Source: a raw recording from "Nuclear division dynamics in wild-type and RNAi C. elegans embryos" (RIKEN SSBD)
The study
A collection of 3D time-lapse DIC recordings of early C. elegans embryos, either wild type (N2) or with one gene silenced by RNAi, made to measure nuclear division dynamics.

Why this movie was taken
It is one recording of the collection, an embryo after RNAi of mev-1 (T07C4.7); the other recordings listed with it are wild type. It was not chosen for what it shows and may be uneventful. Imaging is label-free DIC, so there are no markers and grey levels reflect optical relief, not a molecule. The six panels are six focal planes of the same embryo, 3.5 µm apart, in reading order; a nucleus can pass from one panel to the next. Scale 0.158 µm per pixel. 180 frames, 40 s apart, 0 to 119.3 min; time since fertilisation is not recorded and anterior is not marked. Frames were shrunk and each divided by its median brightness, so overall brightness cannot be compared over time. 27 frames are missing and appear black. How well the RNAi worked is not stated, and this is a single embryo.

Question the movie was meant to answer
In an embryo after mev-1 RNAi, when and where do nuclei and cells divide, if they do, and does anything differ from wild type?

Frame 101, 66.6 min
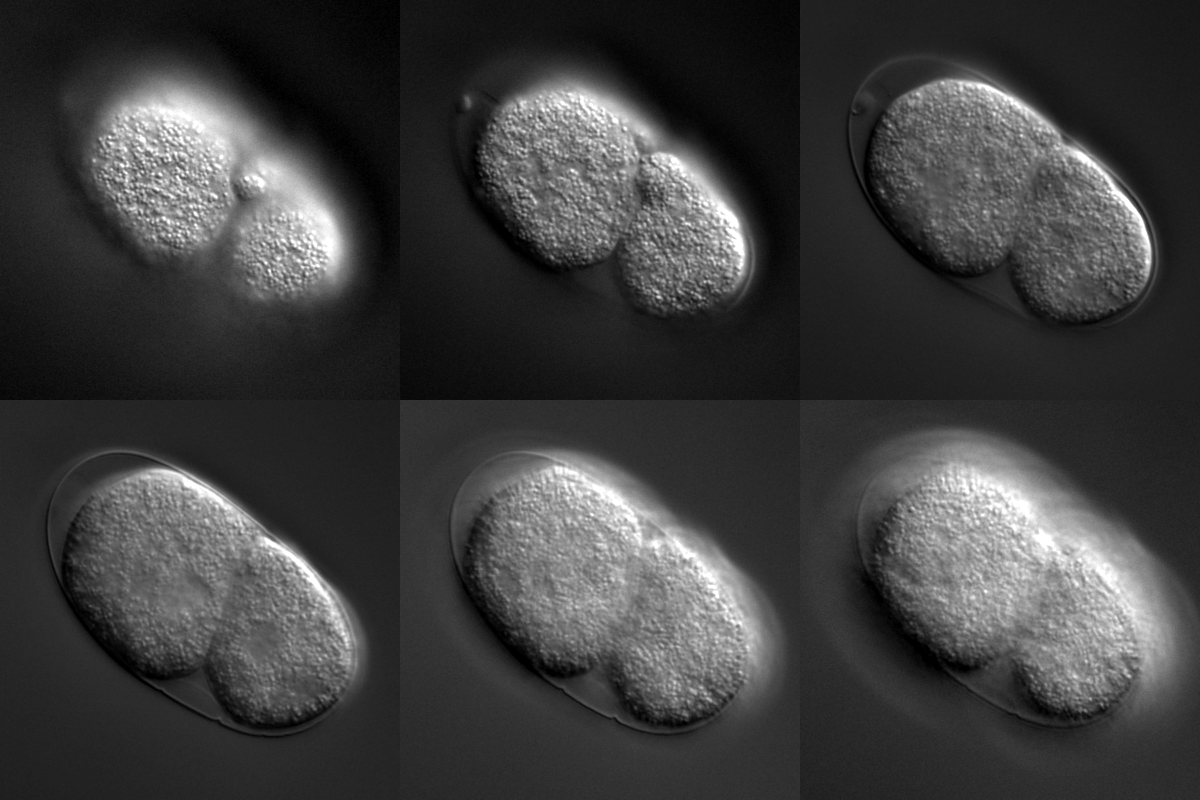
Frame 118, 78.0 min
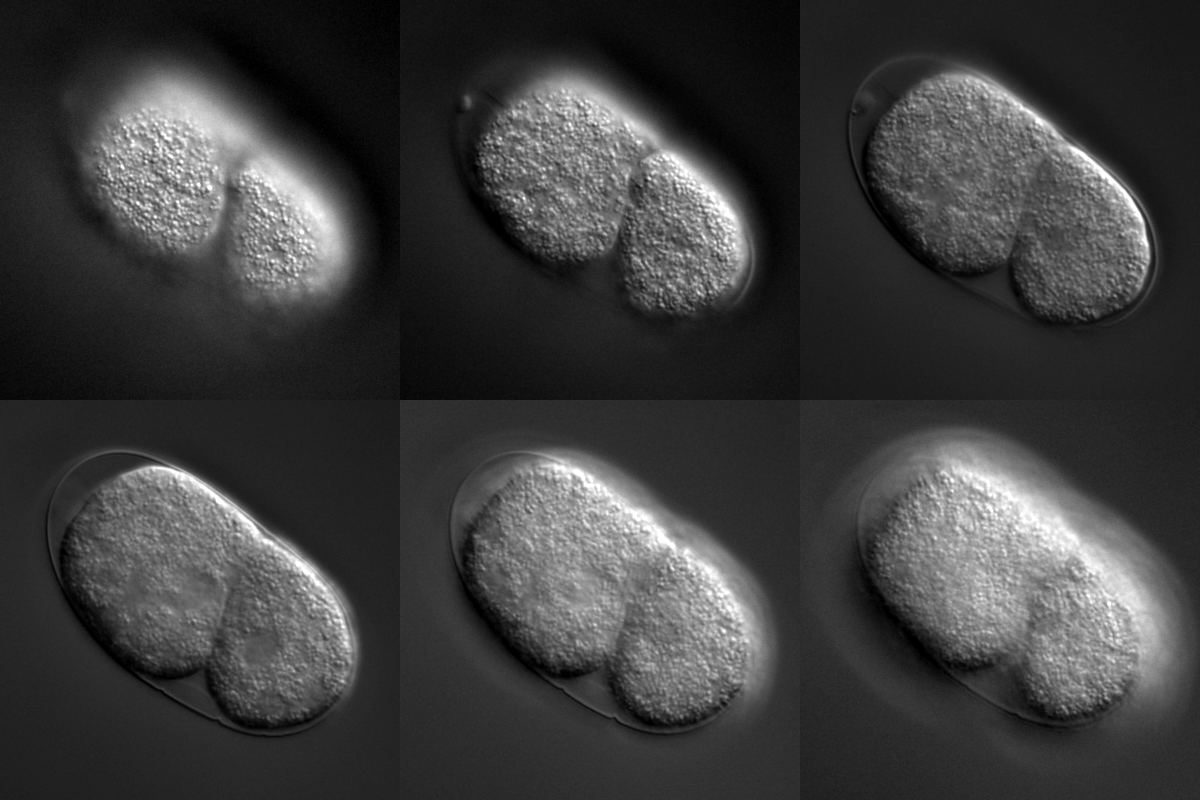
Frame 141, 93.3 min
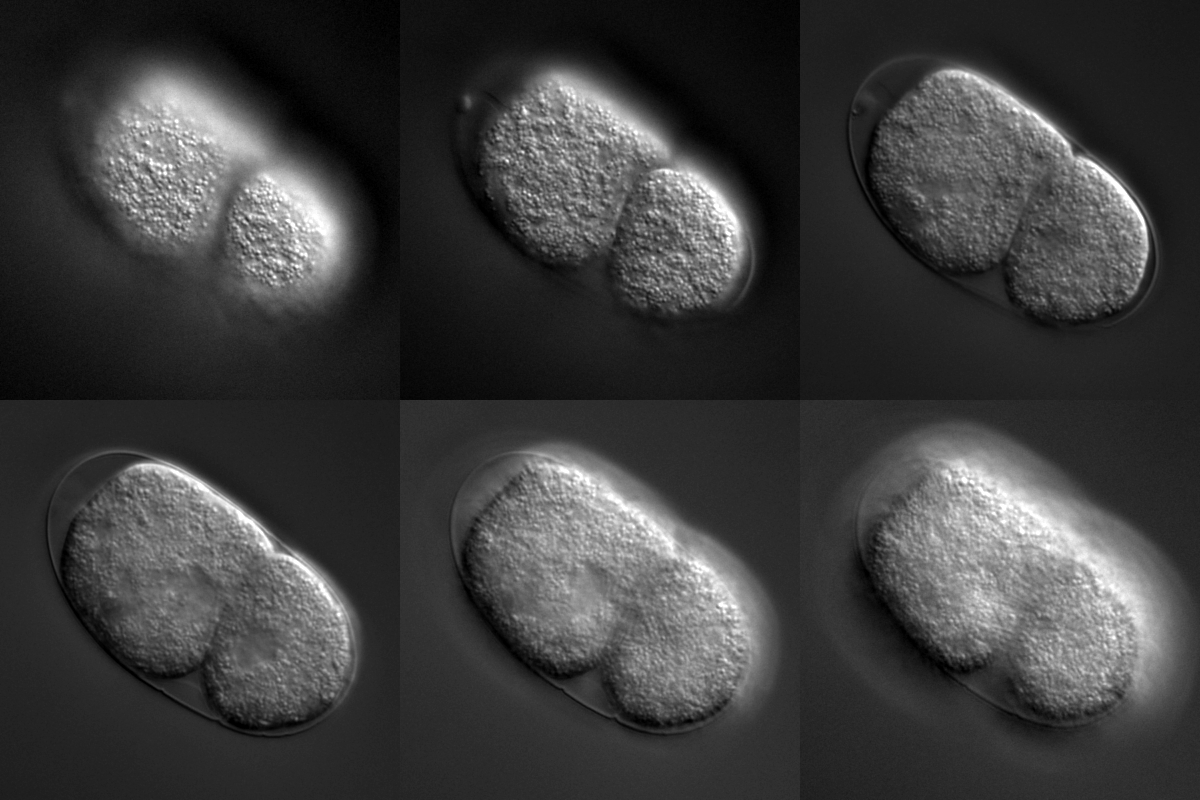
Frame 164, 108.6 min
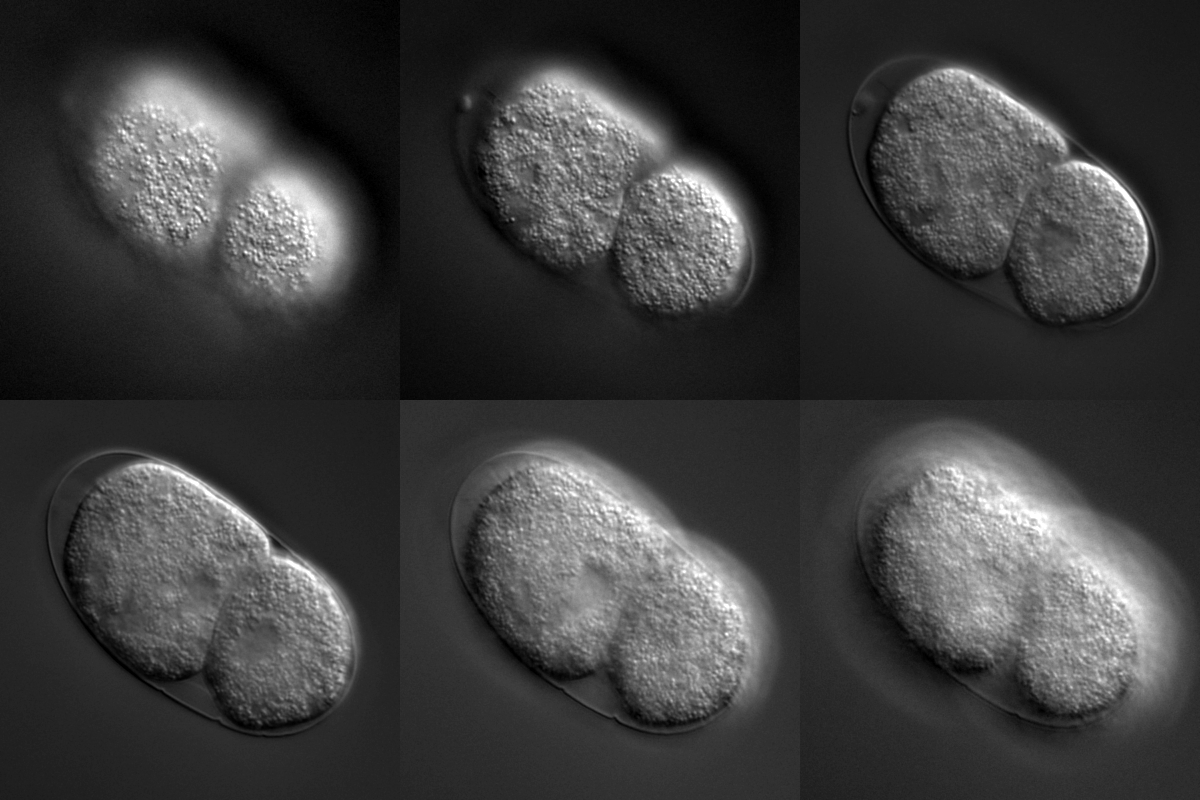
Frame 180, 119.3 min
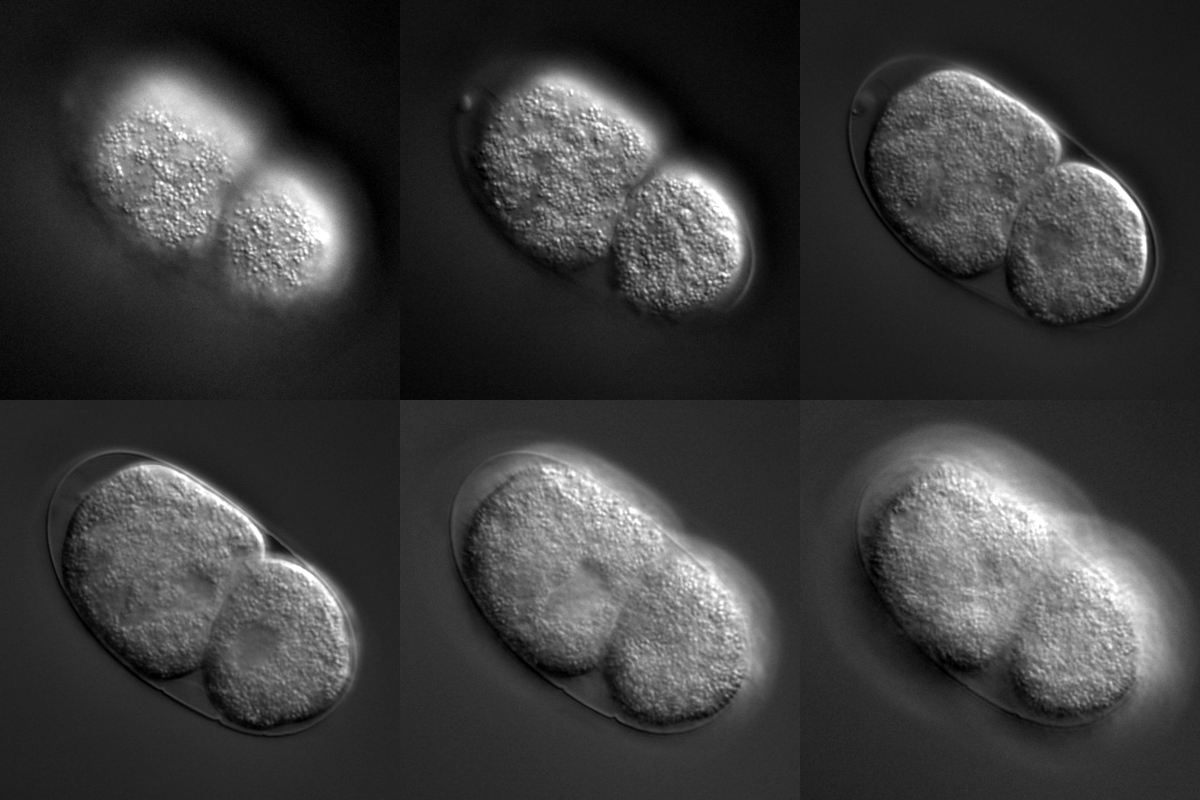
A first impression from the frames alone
P1 keeps a compact nucleus-like disc while AB never shows a clear one. Frames: P1 has a rounded clear zone about 6-8 µm across in the third and fourth planes to the end; AB has only diffuse, shifting yolk-poor areas. Inference: the late mitosis may have ended by slippage, with most chromatin going to P1 and AB inheriting little or none, or AB's chromatin may be scattered in micronuclei too small for DIC. Established: after a normal first division both cells have obvious round nuclei and AB's cycle is faster, so the bias is the reverse of expected. A nucleus in AB hidden between planes 3.5 µm apart is unlikely if of normal size but possible if small.

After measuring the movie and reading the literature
Both cells, not just P1, regain nucleus-like zones
In this single mev-1 RNAi embryo, both daughters of a slow first division, not only the smaller one, show a lasting smooth nucleus-like zone that appears at about the same time, though no DNA marker proves that either zone is a nucleus.

No DNA or envelope marker and no second mev-1 embryo exist, so what the zones are and why they differ cannot be tested. What can be tested is the first reader's visible claim: a nucleus-like disc in P1 and none in AB. The disc is real. The absence is not.

DIC nuclei are smooth patches in granular cytoplasm, and a published detector uses this. The same texture measure finds a smooth zone in both cells of four wild-type two-cell embryos in 37 of 37 frames per cell.

In the mev-1 embryo, smooth zones seen in each daughter in frames 70-90 move away from the division plane and fade; these are probably pole regions (inference). New zones then appear in both cells at about frame 89-91, about 59-60 min. Black frames and averaging leave the order unresolved. From frame 93 on, single unaveraged frames show the zone in 72 of 72 for AB and 72 of 72 for P1. The criterion is loose, firing in up to 56% of frames elsewhere in AB. At a stricter threshold AB still scores 67 of 72 and P1 66 of 72, against at most 10% at 27 other AB positions. AB's zone also occupies z5 in 44 of 44 frames from 123, grows to 6.5 µm, is nearly as smooth as P1's (0.43-0.46 versus 0.41) and is surrounded by rougher cytoplasm on 21-24 of 24 bearings.

Several results limit this. Both zones are rougher than wild-type nuclei (0.17-0.42). AB's is more irregular, its z4 and z5 centres differ by 1-3 µm, and weaker extra zones appear in AB until frame 132. Its edge polarity is weak in some frames, and an earlier pole-like zone shares its sign. A yolk-poor patch therefore remains possible (about 0.25), as does a lobed or fragmented nucleus.

The best reading, about 0.7, is that both daughters rebuilt a small nucleus and then failed to divide until the recording ended, whereas four of four wild-type embryos divided repeatedly. P1's disc looks clearer because it is regular and centred in one plane. Chromatin going mainly to P1 loses its visible support, though DNA content was not measured; slippage is untestable. The link to mev-1 rests on one embryo.

The record gives no phenotype. The nearest paper opened describes anoxia-induced arrest in early embryos; no accessible account of mev-1 RNAi at two cells was found. Interest is low because the central contrast disappears under measurement.

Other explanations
(1) AB's zone is yolk-poor cytoplasm or a centrosomal region, not a nucleus: about 0.25. For: irregular outline, plane shift, texture 0.37-0.58 rather than wild-type 0.17-0.42, and a comparable polarity in the earlier pole-like zone. Against: stays in place for about 60 min, grows, appears with P1's disc, and earlier pole-like zones moved away and faded.

(2) AB's nucleus is lobed or in micronuclei: about 0.25, a sub-case of the best explanation. For: 1-3 µm offset between planes and transient extra zones. Against: a tilted single nucleus sampled every 3.5 µm gives the same.

(3) Most chromatin in P1, AB with little or none (first reader): about 0.1. Its visible premise, no zone in AB, fails; DNA content is untested, so it is not excluded.

(4) Mitotic slippage: not testable, because no chromosomes are visible. A furrow does ingress (frames 65-67).

(5) Arrest from preparation or light damage rather than mev-1: open, one embryo.

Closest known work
Nearest opened paper: PMC1343549 (passages). Anoxic C. elegans embryos arrest at interphase, prophase or metaphase. Same: early divisions stop when respiration is blocked. Differs: acute anoxia in fixed embryos, with no AB/P1 comparison in the passages read. What would be left as new is only an undemonstrated difference in how AB and P1 rebuild nuclei.

PMC1175842 (opened passages): finds DIC nuclei as smooth-texture regions, the principle used here; no mev-1 result in the passages read.

PMC2265476 (opened passages): early-embryo RNAi profiles with a mitochondrial-function class; T07C4.7 not found in the text returned, tables not seen.

PMC12362197 (not opened, search abstract): mev-1 mutants have abnormal embryonic apoptosis, a different phenotype.

PMC2765634 (not opened, search abstract): atad-3 RNAi, another mitochondrial gene, causes embryonic lethality and larval arrest.

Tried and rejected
A hand-drawn AB mask that cut close to the zone was replaced. The <0.6 detector was found too loose on its own (up to 56% of frames at other AB positions), so <0.5 is also reported. 'AB's edge is open', judged by eye in a check, is not borne out by the texture rim measurement (21-24 of 24 bearings) and is withdrawn; irregular shape is kept. Edge polarity is demoted: real wild-type nuclei reach as little as 0.5-1.5 SD, and the pole-like AB zone shares the sign. The order of onset (AB before P1) is withdrawn as unresolved.

Could processing have produced the zone? Temporal averaging: no, single frames give 72/72. No projection was used; each plane was measured separately. Excerpting: all readable frames 93-180 were counted. Shrinking and compression could lower texture generally but should not pick out one place. Choosing the AB position after seeing the data is the remaining bias.

